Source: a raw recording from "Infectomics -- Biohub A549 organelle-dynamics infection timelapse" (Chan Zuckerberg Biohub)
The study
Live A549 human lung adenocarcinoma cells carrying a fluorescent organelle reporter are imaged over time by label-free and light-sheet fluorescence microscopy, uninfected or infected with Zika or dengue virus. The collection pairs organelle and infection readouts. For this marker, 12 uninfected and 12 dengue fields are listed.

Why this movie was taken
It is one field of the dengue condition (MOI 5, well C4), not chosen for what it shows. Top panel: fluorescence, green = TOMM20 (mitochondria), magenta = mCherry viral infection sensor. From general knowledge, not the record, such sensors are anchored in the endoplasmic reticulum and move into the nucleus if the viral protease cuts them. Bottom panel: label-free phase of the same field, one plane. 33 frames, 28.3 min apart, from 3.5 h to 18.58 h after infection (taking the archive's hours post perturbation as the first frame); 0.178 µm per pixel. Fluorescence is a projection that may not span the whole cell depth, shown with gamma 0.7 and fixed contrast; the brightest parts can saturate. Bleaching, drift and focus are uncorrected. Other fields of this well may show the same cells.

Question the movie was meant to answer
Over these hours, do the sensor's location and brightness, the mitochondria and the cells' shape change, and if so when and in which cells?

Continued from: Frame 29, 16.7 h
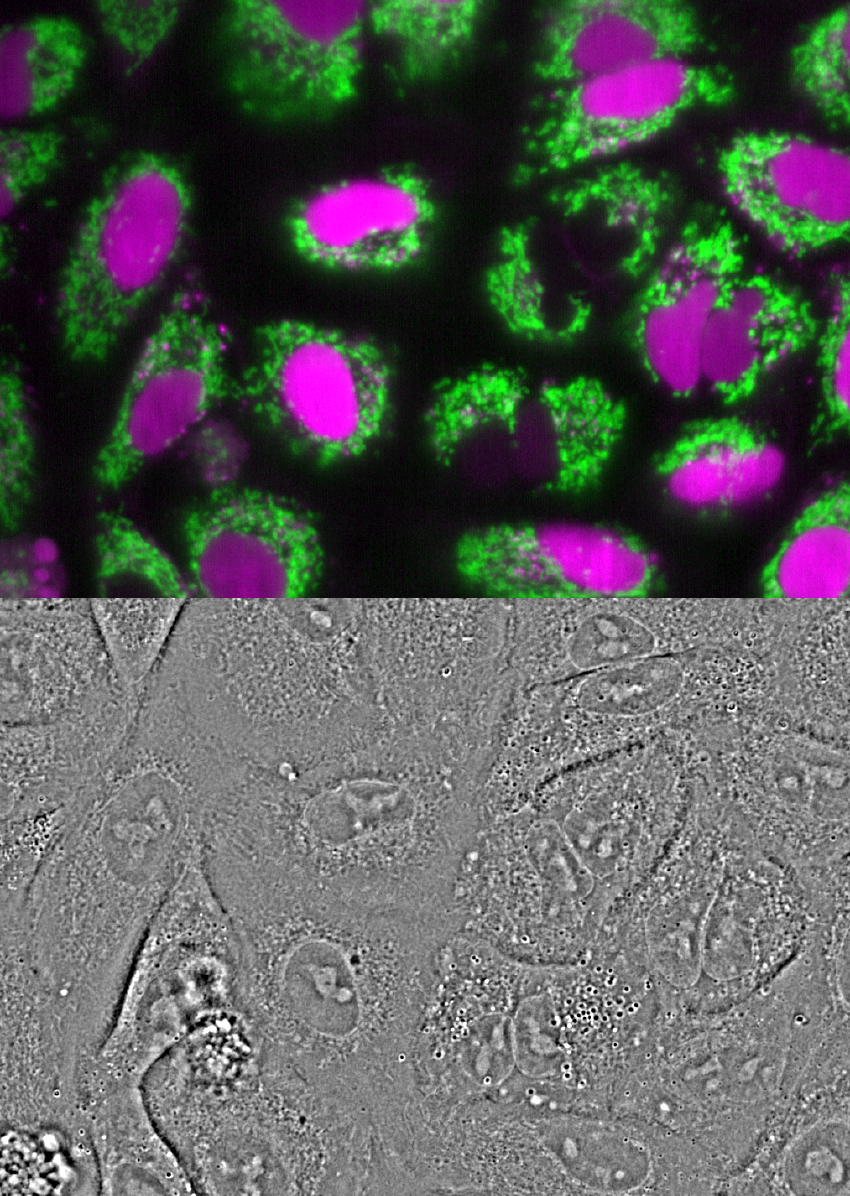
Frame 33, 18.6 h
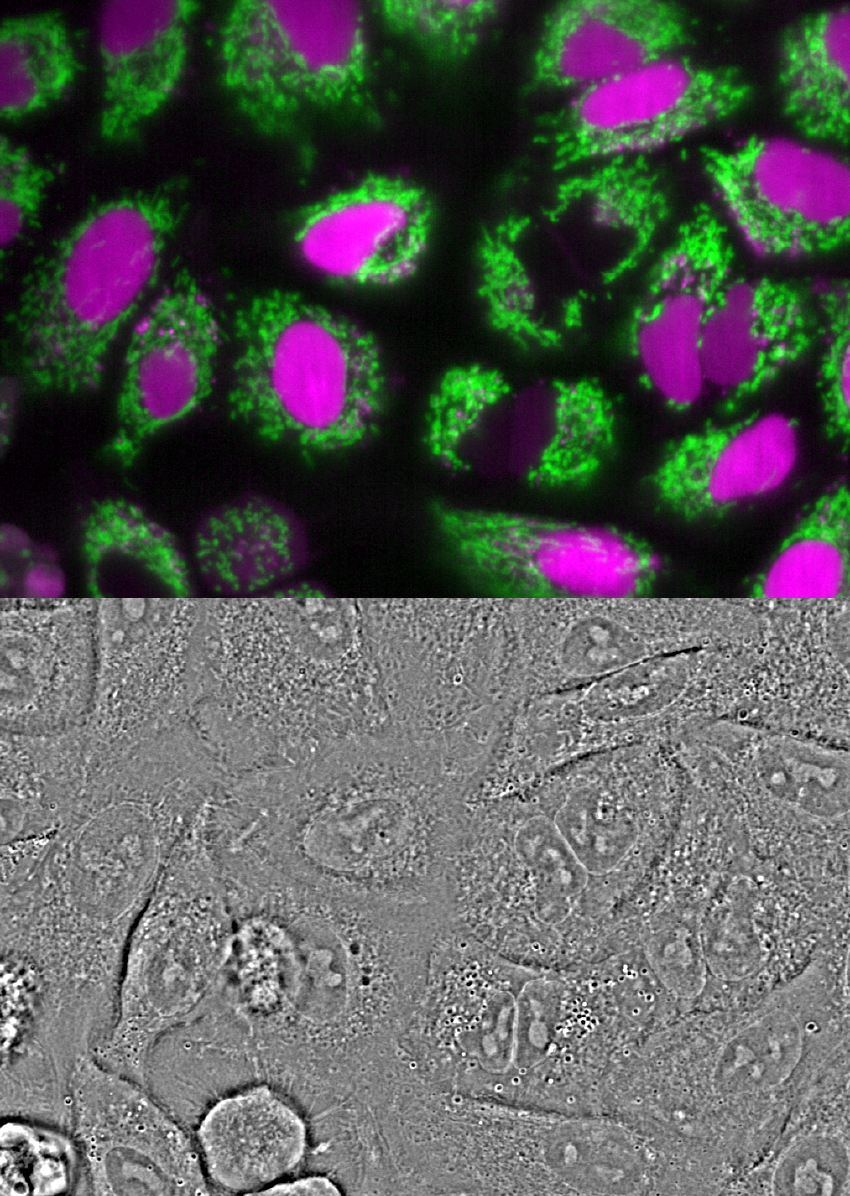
Division and death now proceed side by side. The cell at the lower edge, with a moderately sensor-positive nucleus, rounds up between 17.6 and 18.1 h; its sensor spreads through the cytoplasm and its mitochondria scatter as short pieces, as expected in mitosis. By 18.6 h a smaller, smooth body sits beside another cut off by the field edge, probably its daughters. Thin retraction fibres and an intact outline argue against apoptosis. Meanwhile a left-edge cell, still carrying a mitochondrial network at 17.2 h, collapses into a granular mass by 17.6 h, the third death seen; its nucleus is out of view, so its sensor state is unknown.

The remains of the first dead cell shift onto the central cell, which stays spread. Its former partner survives with a smaller, rounder nucleus but little further sensor gain. The leading nucleus's indentation persists and deepens, so the perinuclear structure is stable, though its identity is unproven.

The sensor-poor pairs remain intact but are not alike. The coarse pair's nuclei are now faintly but evenly filled, one about twice as bright as the other, so some cleavage is likely even with little reporter. The newborn daughters still show dark nuclei with a thin sensor line between them. By 18.6 h nuclear sensor has risen in most cells, unlike in uninfected fields, without blocking division or collapsing mitochondria.

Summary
Dengue RNA is translated at the ER, where viral protease should cut the sensor and send mCherry to the nucleus. The A549 cells began spread at 3.5 h, with dense mitochondrial networks and sensor around nuclei, in puncta and in nuclear envelopes. Compact cells re-spread by 5.4 h, and a sensor-poor cell divided by 7.3 h. Nuclear sensor rose first, from about 5.4–7.3 h, in the left-hand and lower-left corner cells, then steeply from about 9 h in the cell above centre and the central cell. The multinucleate cells at right filled by 11.0 h, the large lower-right cell through 13.4 h, and one of the lower-left pair from about 12 h. The leading nucleus levelled off from 11 h and clipped the display only at 15.3–17.2 h. The large lower-right cell still divided, at 14.3–14.8 h, and its daughters regained bright nuclei by 15.3 h. Three cells collapsed into granular masses, at 15.8, 16.2 and 17.6 h, and a moderately sensor-positive cell rounded at 18.1 h, apparently dividing. Mitochondria were redistributed with spreading and division, but surviving bright cells kept their networks to the end.

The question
The movie answers this largely for the sensor. Nuclear signal rises in most cells, at different times in each, and diffuse perinuclear signal weakens after about 11 h in the early cells. Two uninfected fields show nuclei that stay darker than the surrounding ER to the end, even after a division, while two more dengue fields from this well show the same nuclear filling. That makes infection-dependent cleavage the best reading and general reporter accumulation, compaction or focus unlikely as the main cause. The dengue fields share a well and may overlap, and nothing here stains virus. The newborn sisters stay dark inside through 18.6 h; the coarse pair fills only faintly. Mitochondria and shape change mainly around division (7.3, 14.8, 18.1–18.6 h), re-spreading and death, with no consistent link to sensor: one dying cell had a dim nucleus, one a moderately bright one, and one was out of view.

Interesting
1. A sensor-rich cell completed mitosis (13.9–15.3 h), its sensor dispersing and then re-entering both daughter nuclei. The division is certain, and infection is likely because uninfected nuclei do not fill. Early infection therefore probably permits division. Test: track divisions in infected and protease-inhibited cells, then stain NS3 or double-stranded RNA.

2. Touching partners respond separately. In the lower-left pair one nucleus filled from about 12 h while the other stayed dim until that cell died, and the coarse pair's nuclei differ about twofold. This fits separate cytoplasms with independent infection, or one partner never infected; it argues against binucleate cells. Which holds is a guess. Test: membrane label, then double-stranded RNA staining of tracked pairs.

3. The leading cell's nucleus is indented from 15.8 h by a perinuclear region ringed by mitochondria. Notched or lobed nuclei are also seen late in other dengue fields of this well, though not counted. It could be dengue-remodelled ER, since related viruses cluster replication vesicles on one side of the nucleus in A549 cells (PMC13288479), or an ordinary Golgi–centrosome cluster. The persistence is well supported, the identity a guess. Test: stain double-stranded RNA, NS4B, Golgi and centrosomes, followed by correlative electron microscopy.

